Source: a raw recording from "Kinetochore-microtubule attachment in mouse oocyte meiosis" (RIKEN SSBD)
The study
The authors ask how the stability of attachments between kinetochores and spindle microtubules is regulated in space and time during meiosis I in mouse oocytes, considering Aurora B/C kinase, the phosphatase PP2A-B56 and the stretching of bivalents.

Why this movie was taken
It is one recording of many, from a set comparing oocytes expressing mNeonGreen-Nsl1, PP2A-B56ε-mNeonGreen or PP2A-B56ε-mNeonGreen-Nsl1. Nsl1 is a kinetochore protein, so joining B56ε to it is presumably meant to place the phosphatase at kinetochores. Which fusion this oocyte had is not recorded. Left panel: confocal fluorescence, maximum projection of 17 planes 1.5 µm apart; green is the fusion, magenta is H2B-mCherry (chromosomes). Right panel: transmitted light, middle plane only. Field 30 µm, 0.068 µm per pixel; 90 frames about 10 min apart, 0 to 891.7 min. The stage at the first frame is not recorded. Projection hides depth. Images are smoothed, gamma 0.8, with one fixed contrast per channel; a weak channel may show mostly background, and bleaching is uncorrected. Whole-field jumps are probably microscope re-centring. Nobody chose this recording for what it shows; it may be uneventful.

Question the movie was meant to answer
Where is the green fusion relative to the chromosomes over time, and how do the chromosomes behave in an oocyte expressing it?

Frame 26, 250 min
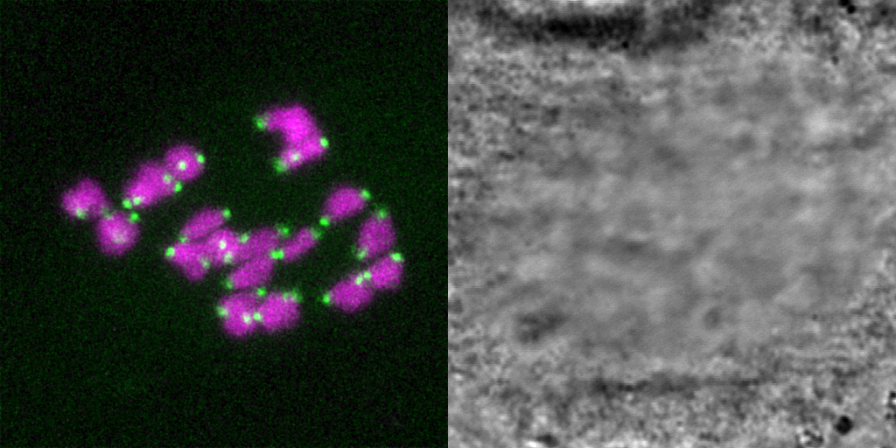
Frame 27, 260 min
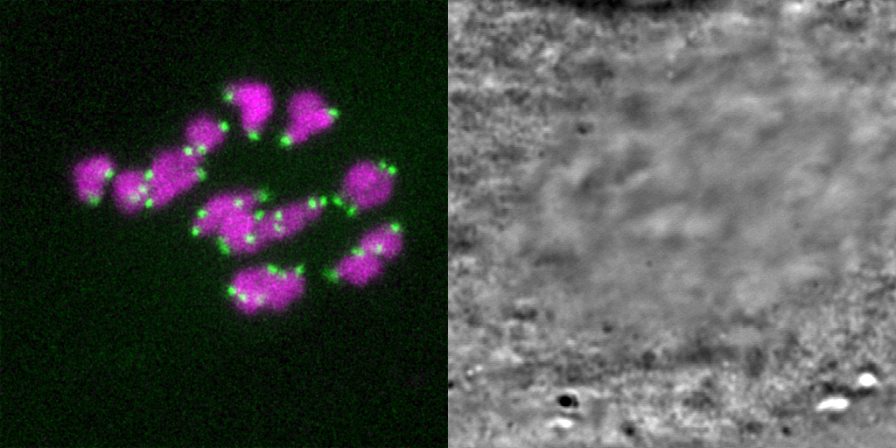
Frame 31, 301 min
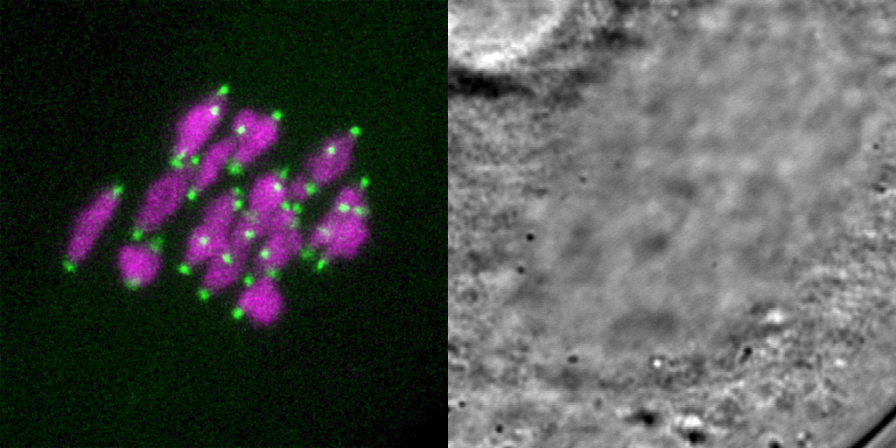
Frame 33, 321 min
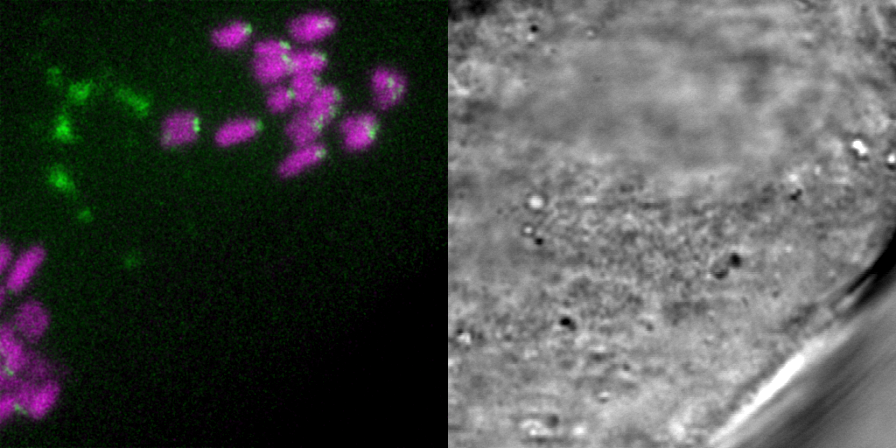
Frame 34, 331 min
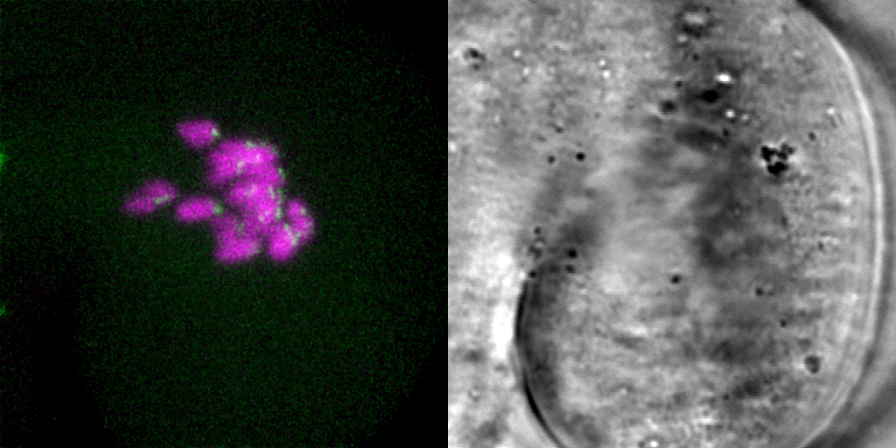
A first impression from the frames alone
The fusion appears in several discrete patches between the sets as kinetochores dim. Frames: at 321 min irregular patches lie well away from H2B while kinetochore foci fall by about half; they are near the edge of view at 331 min. The patches are separate, not one continuous band. Inference: a B56-containing fusion may load onto microtubule bundles of the central spindle. They could also be kinetochore material stripped from chromosomes or cytoplasmic aggregates. Established: B56 joins central-spindle complexes in other cells, whereas Nsl1 alone is not expected there.

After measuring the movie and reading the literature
Kinetochore-tagged protein appears between chromosomes separating in an oocyte
In one of three mouse oocytes seen dividing, the green-tagged protein that normally marks chromosome attachment sites also appeared, within one 10-minute interval, as a broken arc of bright patches in the empty space between the two separating chromosome groups; what the patches sit on was not tested.

The claim's decisive tests, a microtubule or midzone marker, a CENP-C marker and identified constructs, cannot be run on these files. What follows is a localisation seen in 1 of 3 dividing oocytes, clearly in one frame.

Homologues separate in L12 at about 311 min. At 321 min (frame 33) the green fusion, until then on kinetochores, also forms a broken arc of seven patches between the sets. They lack H2B signal, are 1.5-2 times as wide as kinetochore foci in the larger cases, and the brightest reach 1.6-1.9 times the frame's kinetochore level. They are absent ten minutes earlier and no pixel is clipped. The observation is real. At 331 min only two slivers remain at the cut edge. Green slivers recur there at frames 39-42 and 46, near the neck between the daughters; a midbody is possible, but continuity is not shown.

Kinetochores dim by about half, but equally in L5 and L6, which have no patches. The dimming thus does not show transfer. L5 and L6 show no such patches, and pasted copies of L12's would be detected at 0.2-0.3 of their relative brightness. Their later interzones are partly out of view, and a lower threshold gives some weak blobs in L5, probably haze.

The patches lie 9-17 µm from the retained set, around the interzone's middle, which suits the central spindle. Against it, they all fall on one side of the rough axis and spread nearly 8 µm along it, unlike a tight equatorial band. The axis is approximate because one set is cut off.

L12 shares low nuclear signal and poor alignment with L10, while L5 and L6 share high nuclear signal and orderly plates. With two fusions in the file name, L12 is probably B56ε-Nsl1, by inference only. One oocyte against two cannot establish that B56 causes the patches.

I put midzone loading at about 50%. Aggregated fusion protein is the main rival (30%): L5 grows a rod away from chromosomes some 200 min after anaphase. Shed kinetochore material is less likely (12%).

Could the processing have made it? Projection cannot create the signal, but it hides depth, so patches may lie above or below the spindle, and smoothing and 10-minute sampling may merge patches or miss brief ones. Gamma and fixed contrast make intensities only relative.

The nearest paper opened, PMC7108865, together with the review PMC12357305, describes B56 with KIF4A at the mitotic central spindle. What would be new is this in oocyte meiosis I. Ten searches of open papers found no such report, but the source paper itself could not be opened. This is a modest lead.

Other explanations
1) Aggregates or inclusions of the overexpressed fusion, about 30%. For: L5 grows a rod off chromosomes at frames 65-76, so such assemblies occur in the dataset; L12's patches are irregular and one-sided. Against: none in frames 22-32, seven at once, only in the interzone. 2) Kinetochore material shed or pulled off, about 12%. For: frame 32 has elongated low-H2B foci (red 35-36, about 1.4 x 0.6 µm); linearised sums are roughly balanced, 2.30 million before, against patches 0.70 plus about 0.75 on the imaged foci at frame 33, a second set being mostly out of view (uncalibrated). Against: kinetochores dim equally in L5 (546 to 283) and L6 (439 to 296) with no patches; chromosomes retain foci. 3) Imaging artefact as sole cause, about 5%. No clipping, normal kinetochores in the same frame, no matching object in transmitted light. 4) Other structures in the same projection, such as cortical or membrane material, about 3%: depth is lost, so not excluded.

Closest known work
Nearest opened: PMC7108865 (passages read): KIF4A binds PP2A-B56; cites Bastos et al. 2014 (not opened) for the KIF4A-PP2A-B56 complex regulating the anaphase central spindle. Same: B56 at the midzone in anaphase. Differs: mitotic cells, no kinetochore fusion. What is left as new: an interzone signal of a (probable) B56ε-Nsl1 fusion in mouse oocyte anaphase I, in one oocyte. PMC12357305 (passages read): review; KIF4A as central-spindle partner and a proposed redirection of B56 from BubR1 to KIF4A in anaphase; its meiosis passages place B56 at centromere and kinetochore. PMC7072534 (passages read): mouse oocyte review; no midzone hit. PMC6398977 (passages read): YFP-B56 isoforms in HeLa arrested in nocodazole; no midzone hit. PMC7787666 (C. elegans oocytes): found, not opened.

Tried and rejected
A check failed on a missing module. A noise-scaled blob search gave 196 hits in L5, where background is uneven; it was replaced by a detector normalised to kinetochores, which finds the L12 patches and the L5 rod and nothing in the L5/L6 interzones at 0.3, with a pasted-patch sensitivity test. At 0.15 it gives 7 blobs in L5 frame 46 and 1 in frame 47. Kinetochore dimming as evidence of transfer was rejected: L5 and L6 dim alike. Left-edge maxima carrying chromosome red, or weak ones, were not counted. An earlier draft overstated patch width and the number of searches; corrected.

